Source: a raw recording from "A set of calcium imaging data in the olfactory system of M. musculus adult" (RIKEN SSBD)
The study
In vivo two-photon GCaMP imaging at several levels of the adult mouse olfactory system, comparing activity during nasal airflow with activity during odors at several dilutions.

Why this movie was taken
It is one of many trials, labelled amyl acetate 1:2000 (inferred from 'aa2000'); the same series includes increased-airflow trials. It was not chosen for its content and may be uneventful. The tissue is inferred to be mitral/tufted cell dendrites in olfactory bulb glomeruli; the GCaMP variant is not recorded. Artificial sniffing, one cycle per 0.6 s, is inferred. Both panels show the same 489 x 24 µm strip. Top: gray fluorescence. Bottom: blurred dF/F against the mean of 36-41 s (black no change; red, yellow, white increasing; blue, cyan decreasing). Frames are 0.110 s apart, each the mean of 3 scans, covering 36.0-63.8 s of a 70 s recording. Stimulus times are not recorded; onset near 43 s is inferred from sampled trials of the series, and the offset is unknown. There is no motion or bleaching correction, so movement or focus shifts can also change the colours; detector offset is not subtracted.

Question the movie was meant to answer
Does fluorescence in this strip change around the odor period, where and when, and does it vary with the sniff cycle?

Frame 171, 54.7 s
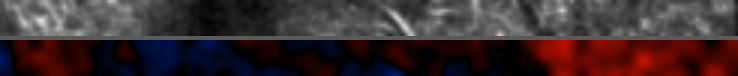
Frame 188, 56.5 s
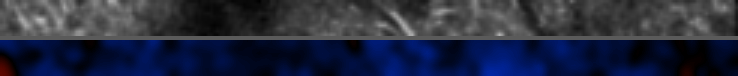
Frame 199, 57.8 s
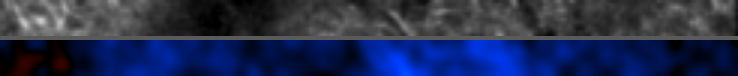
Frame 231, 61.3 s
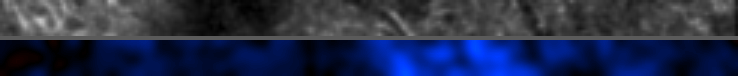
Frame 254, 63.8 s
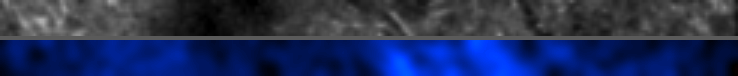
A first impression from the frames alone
Inhalation keeps its rhythm but loses most of its effect in the central tufts for seconds after the odor. Seen: after the odor the sniff step in the central tufts is about a third of its pre-odor size, while the inner first patch keeps about three-quarters or more of its swing in the same frames. Airflow is therefore still entering, and the loss of gain is local. During the odor the central step had stayed near its early size, so the loss appears when the odor goes. It lasts at least six seconds without clear recovery. Established: GABA-B inhibition of sensory terminals is slow, and adaptation of sensory neurons can be slower still. Inference: either could outlast the odor here. A lower resting calcium moving the indicator onto a less sensitive part of its curve is another explanation that needs no change in input.

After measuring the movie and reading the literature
After an odor, some glomeruli barely register sniffs
In one recording, for about six seconds after an odor response ended, one part of a mouse's olfactory bulb gave only about a fifth to two-fifths of its usual calcium pulse to each sniff, while a nearby patch that the odor did not excite kept about four-fifths.

The tests that would name the cause could not be run: there is no blank trial, repeat odor trial, sensory-terminal movie or drug test. What follows rests on one odor trial and one airflow trial.

Before the odor, each artificial sniff raises fluorescence in the central tufts by a regular pulse. After the odor response decays the pulse remains but is much smaller: 35.8 to 6.9-9.2 units in the main tuft region, and 31.0 to 10.6-13.2 in the adjoining curved dendrite. In both, 10 of 10 post-odor cycles are smaller than any pre-odor cycle; in the inner first patch 3 of 10 are, and that patch keeps 78% of its amplitude. Air is therefore still moving and the large loss is local. The first reader's observation holds, except that the main tuft pulse was already about 25% down late in the odor, and both regions recover slightly at the end.

Lateral motion, clipping and display gamma do not explain it. Dimming alone would shrink mean and pulse together; in the main tuft the pulse falls to 22% and the mean to 68%. Some defocus cannot be excluded, as tuft contrast falls modestly. An indicator that becomes insensitive at low calcium is a stronger rival than I first reported. For the main tuft, 0 of 3145 curves fit both late-odor and post-odor pulses; for the curved dendrite, 191 of 2550 do.

The airflow movie gives no selective repeat. All six regions lose amplitude afterwards, the first patch and tufts to about two-thirds, partly with dimming. Local drive predicts loss across columns in the odor trial (rho -0.68) but not in the airflow trial (rho -0.22). Nor does the odor-excited region x290-370 lose much (0.88). Use-dependence is thus a suggestion, not a result.

In each central region, mean and pulse before and after the two stimuli lie on a line (r about 0.98), as expected if both reflect one sniff-driven calcium signal smoothed over 0.8-1.0 s. I infer that the dip below baseline and the smaller step are probably one event. Sensory adaptation or presynaptic inhibition could cause it; postsynaptic change is not excluded.

The nearest paper opened, PMC4585128, shows minutes-long, peripherally caused habituation of glomerular odor responses. GABA-B control of input gain is also known. What is left as new is the loss of the clean-air sniff pulse in the first seconds after odor, in two regions of one trial. The probable source paper, Iwata et al. 2017, could not be read and may show it. I rate this a modest new case of known adaptation.

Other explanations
1. INDICATOR NONLINEARITY AT LOWER CALCIUM, about 20% as main cause. Hill curves with an unchanged calcium swing: for x430-520, 13 of 3145 parameter sets match the post-odor amplitude within 30%, and 0 of 3145 also match the late-odor amplitude. For x375-420, 191 of 2550 match both. So it is unlikely alone in the main tuft but not excluded in the curved dendrite. The lowest predictions need a steep curve (exponent 5) and a zero-calcium level almost at the post-odor trough. Against it in the tuft: at a mean of 0.278-0.305 during offset, amplitude is 22-25, versus 36 at a pre-odor mean of 0.297.

2. DEFOCUS, DRIFT OR BLEACHING, about 5% as main cause. Proportional dimming would keep amplitude/mean constant; it falls to 0.33 in x430-520 and 0.58 in x375-420 but stays 0.93 in the first patch. Against full dismissal: fine contrast in the tuft drops 0.180 to 0.154, which lower tuft signal or slight defocus could give; axial movement cannot be measured. Dimming probably explains the first patch.

3. WEAKER AIRFLOW AFTER THE STIMULUS, about 5% in the odor trial because the first patch keeps its pulse. Credible for the airflow trial, where loss is widespread.

4. POSTSYNAPTIC INHIBITION OR AFTERHYPERPOLARIZATION, about 20%, counted inside 'local loss'. Not tested here; PMC8059884 reports that suppressed mitral/tufted signals nearly always accompany reduced glutamate input.

Residual about 5%: chance fluctuation of one trial or an unlisted cause.

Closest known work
NEAREST: PMC4585128 (opened by passages). 30 s of odor lowers later glomerular odor responses in mitral/tufted GCaMP2 mice for minutes, with recovery by 6 min, attributed to sensory neuron adaptation. Same: reduced glomerular responsiveness after odor. Differs: tests odor again at 1 min or more. Left as new: the clean-air sniff pulse in the first 6 s after odor, in one trial.

PMC8059884 (opened): mitral/tufted suppression usually accompanies reduced glutamate, possibly sensory adaptation; scored up to 0.5 s after offset.
PMC8578712 (opened): presynaptic GABA-B inhibition sets the gain of inhalation-linked glutamate input; no post-odor clean-air gain in passages read.
PMC6597857 (opened): bulb cells are patterned by clean-air inhalation; no post-odor loss in passages read.
PMC3610170 (opened): sniff-triggered responses habituate during odor.
PMC6397952 (opened): history-dependent adaptation proposed for odor concentration changes.
PMC7378796 (opened): sniff locking of sensory and output neurons.
PMC3027679 (opened): nasal airflow alone can pattern mitral/tufted firing.
Not available: PMC3761593, PMC6596515, PMC4299258.

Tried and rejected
Rejected as causes of the central loss: sniff-locked lateral motion (at most 0.05 px), clipping and noise floor, purely proportional dimming, global airflow loss in the odor trial, and display gamma.

Rejected claims of mine or the first reader: that the loss is unique to odor (airflow trial also loses amplitude); that loss generally follows local drive (rho -0.22 after airflow); that an indicator curve is excluded everywhere (191 of 2550 sets fit x375-420; my first grid in a check was too narrow).

Projection and excerpting: each frame averages 3 scans and the strip is lightly smoothed, equally before and after, so neither can reduce one region's pulse selectively in time. Region averaging could hide phase spread but not in all pixels of a selective patch; this was not tested pixel by pixel. The excerpt ends at 63.8 s, so recovery after that is unseen. x0-100 was unusable as a control (noisy fits, irregular transients). One script failed and was rerun.

